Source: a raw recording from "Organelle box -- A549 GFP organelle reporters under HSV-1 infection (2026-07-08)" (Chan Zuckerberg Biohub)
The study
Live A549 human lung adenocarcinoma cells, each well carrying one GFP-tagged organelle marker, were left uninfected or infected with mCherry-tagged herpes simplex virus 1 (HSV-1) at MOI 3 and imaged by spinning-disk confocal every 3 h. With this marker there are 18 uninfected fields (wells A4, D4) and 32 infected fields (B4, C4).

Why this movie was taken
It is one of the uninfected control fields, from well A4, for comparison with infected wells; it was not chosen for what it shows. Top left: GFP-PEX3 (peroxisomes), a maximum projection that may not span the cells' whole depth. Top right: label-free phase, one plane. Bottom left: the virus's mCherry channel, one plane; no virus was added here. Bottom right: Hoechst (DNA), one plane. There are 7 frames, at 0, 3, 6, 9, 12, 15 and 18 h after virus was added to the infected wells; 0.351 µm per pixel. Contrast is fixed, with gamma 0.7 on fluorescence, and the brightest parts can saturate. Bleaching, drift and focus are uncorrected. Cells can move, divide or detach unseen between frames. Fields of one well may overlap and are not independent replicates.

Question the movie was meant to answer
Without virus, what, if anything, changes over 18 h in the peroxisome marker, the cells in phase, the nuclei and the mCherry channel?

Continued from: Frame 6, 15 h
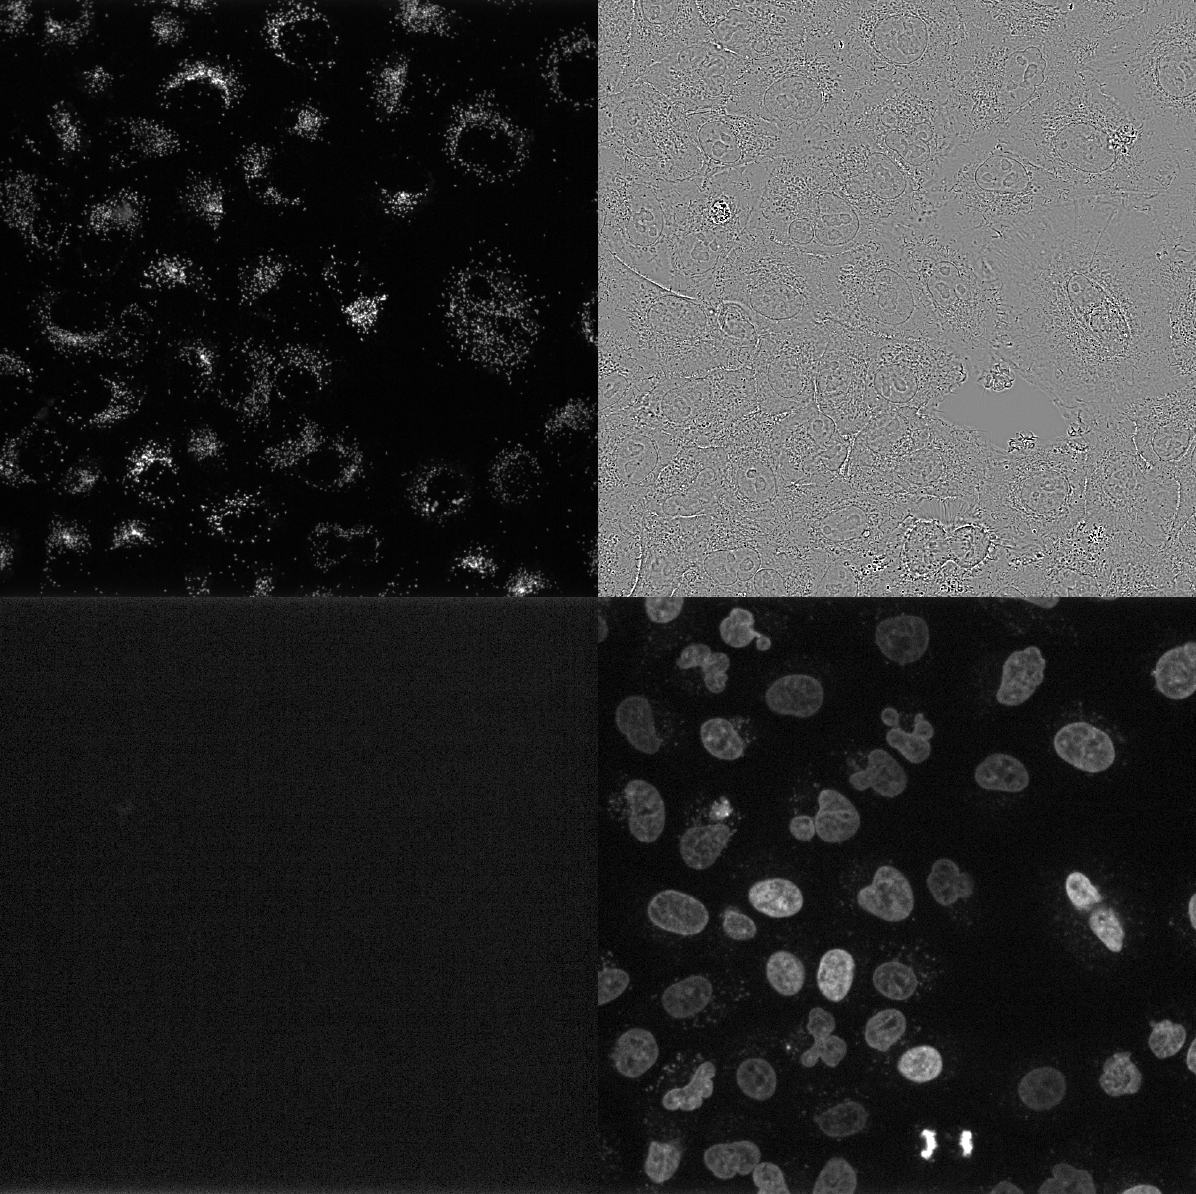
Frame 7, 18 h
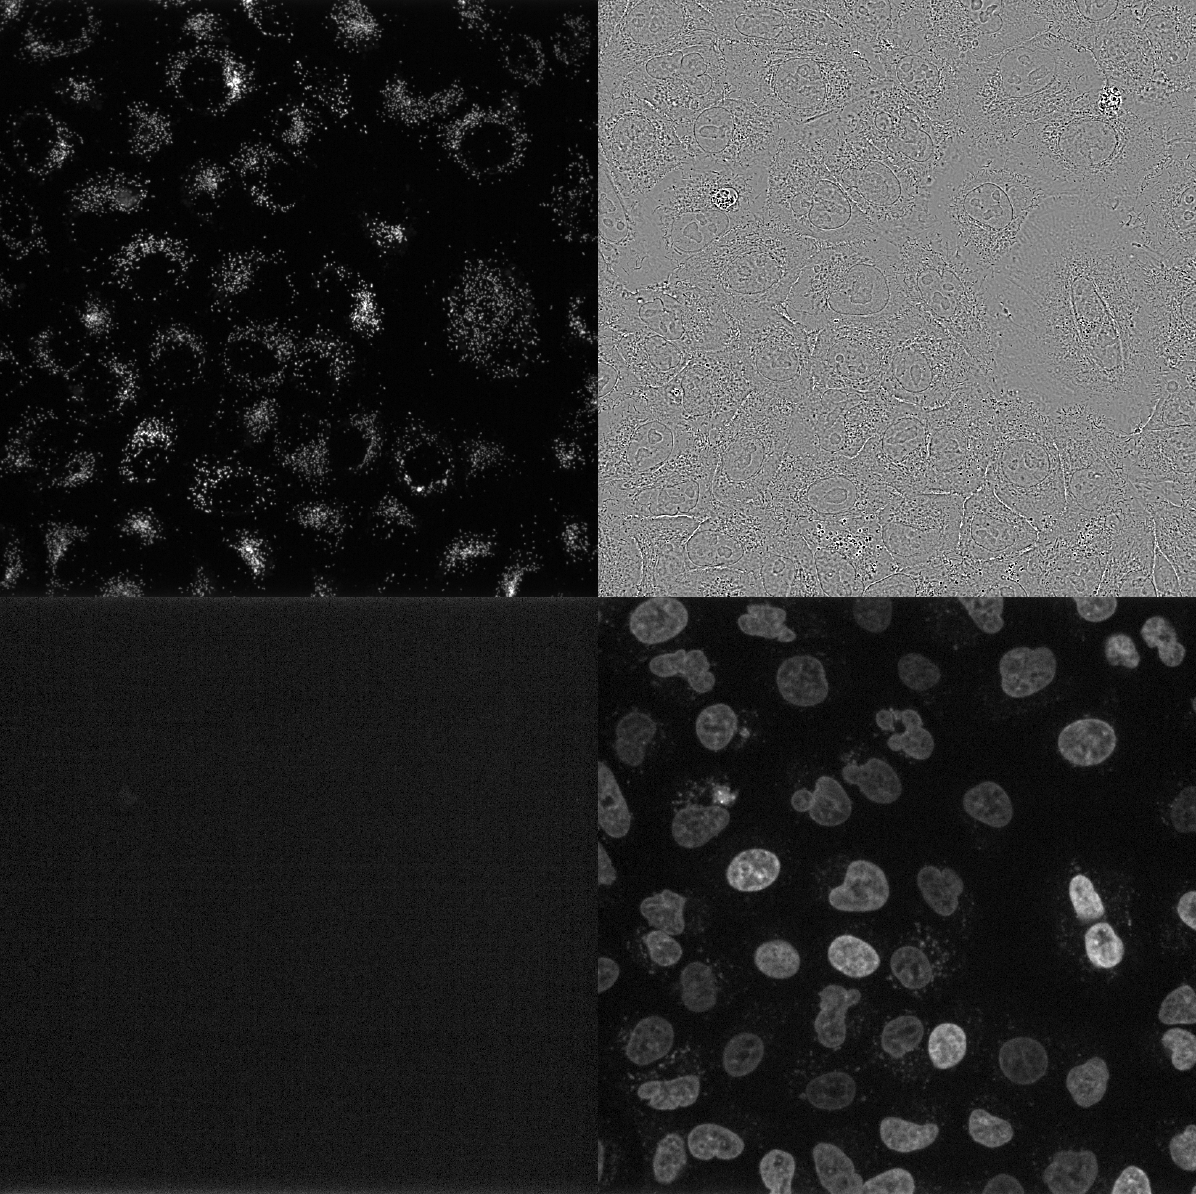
The dividing cell at the lower edge has finished: two decondensed nuclei now lie about 29 µm apart in flat cytoplasm. Each has its own PEX3 cluster, so both daughters received peroxisomes. At upper right, two smaller nuclei and sparser puncta replace a large, peroxisome-ringed nucleus, which suggests another division, though migration could also explain it.

Spreading neighbours have covered the last large gap. In the probably binucleate cell the nuclei have drifted further apart, to about 18 µm between centres, without condensing, and its peroxisomes still surround them. In a left-central cell, a PEX3 cluster has opened into a ring, whereas a cell right of centre keeps a compact cluster. Such rearrangement probably reflects changing cell shape and microtubule organisation.

Lobed nuclei and attached satellites persist in intact cells. The faint mCherry patch still follows the granular inclusion. Over 18 h, this uninfected field therefore shows division, crowding and repeated peroxisome repositioning, but no spreading viral-like signal or widespread cell rounding. Resolvable PEX3 puncta roughly doubled along with the nuclei, so this count gives no sign of a large change in peroxisomes per cell, although puncta in dense clusters merge and each has become dimmer.

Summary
Uninfected A549 cells grew, divided and moved until they covered almost the whole field. Separable nuclei rose from about 27 to 54, though migration into the field also contributed. Cells were in anaphase or telophase at 0 h and late anaphase at 15 h; two more had rounded up, probably in mitosis, at 9 h; and further divisions, several with near-halved Hoechst in each daughter, fell between frames. At both 0 and 15 h, PEX3-marked peroxisomes lay in both halves of the dividing cell, and both daughters later held their own clusters (3 and 18 h), so inheritance needs no single organelle cluster. In interphase, peroxisomes moved between compact clusters, crescents and perinuclear rings. Microtubule-based transport and changing cell shape probably drive this, but neither motors nor microtubules were imaged. Bare substrate shrank from about 25% of the field at 0 h to 10% at 6 h, 1% at 15 h and none detectable at 18 h. Lobed nuclei deformed but persisted, without widespread rounding or detachment.

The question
Largely answered for uninfected fields. Without virus, peroxisomes stay punctate but reposition repeatedly (compare 0, 9, 15 and 18 h), and sparse puncta accompany division at 15 h. Resolvable puncta roughly doubled with the nuclei (about 58 per nucleus at 0 h, 64 at 18 h), while the median punctum dimmed by about 30%; three other uninfected fields from wells A4 and D4 dimmed by about a quarter. In phase, the sheet becomes confluent, with only scattered mitotic rounding. Median nuclear Hoechst falls by about 45% while its field total stays within about 15%, as expected if divisions share out the dye, although the total fell by about a fifth to a quarter in both D4 fields, so bleaching or focus also matters. The mCherry channel stays near background, apart from one faint patch that tracks a granular inclusion and is probably autofluorescence. In one infected field (B4), by contrast, whole cells fill with mCherry from 9 h, gaps reopen and total PEX3 signal falls by more than half. Peroxisome size was not measured, puncta merge in dense clusters, and a few fields per condition do not establish the virus's effect.

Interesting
1. The large, probably binucleate cell never visibly entered mitosis, while its nuclear centres drifted from about 10 to 18 µm apart. A tetraploid arrest is possible (A549 has wild-type p53 [PMC6835885]), but failed cytokinesis alone did not arrest human fibroblasts [PMC554097], and 18 h is too short to show arrest; low confidence. Test with membrane labelling, p21 staining, EdU and longer tracking.

2. Lobed and satellite-bearing nuclei near the centre kept recognisable shapes from 6 to 18 h, and new ones appeared where nuclei had probably just divided (3 and 15 h). Persistence is fairly certain; missegregation or a weak lamina is a guess. Test with lamin A/B1 and centromere staining, z-stacks and lineage tracking.

3. Two phase-dense granular inclusions differ. One shows faint mCherry-channel signal and a steady haze in the GFP projection throughout, and bright Hoechst granules only from 9 h; the other, at upper right, has weaker GFP-channel haze and neither of the others clearly. They could be different lysosomal or engulfed cargoes, although focal plane may explain it; low confidence. Test with LysoTracker, LAMP1, spectral imaging and z-stacks, plus unstained controls.

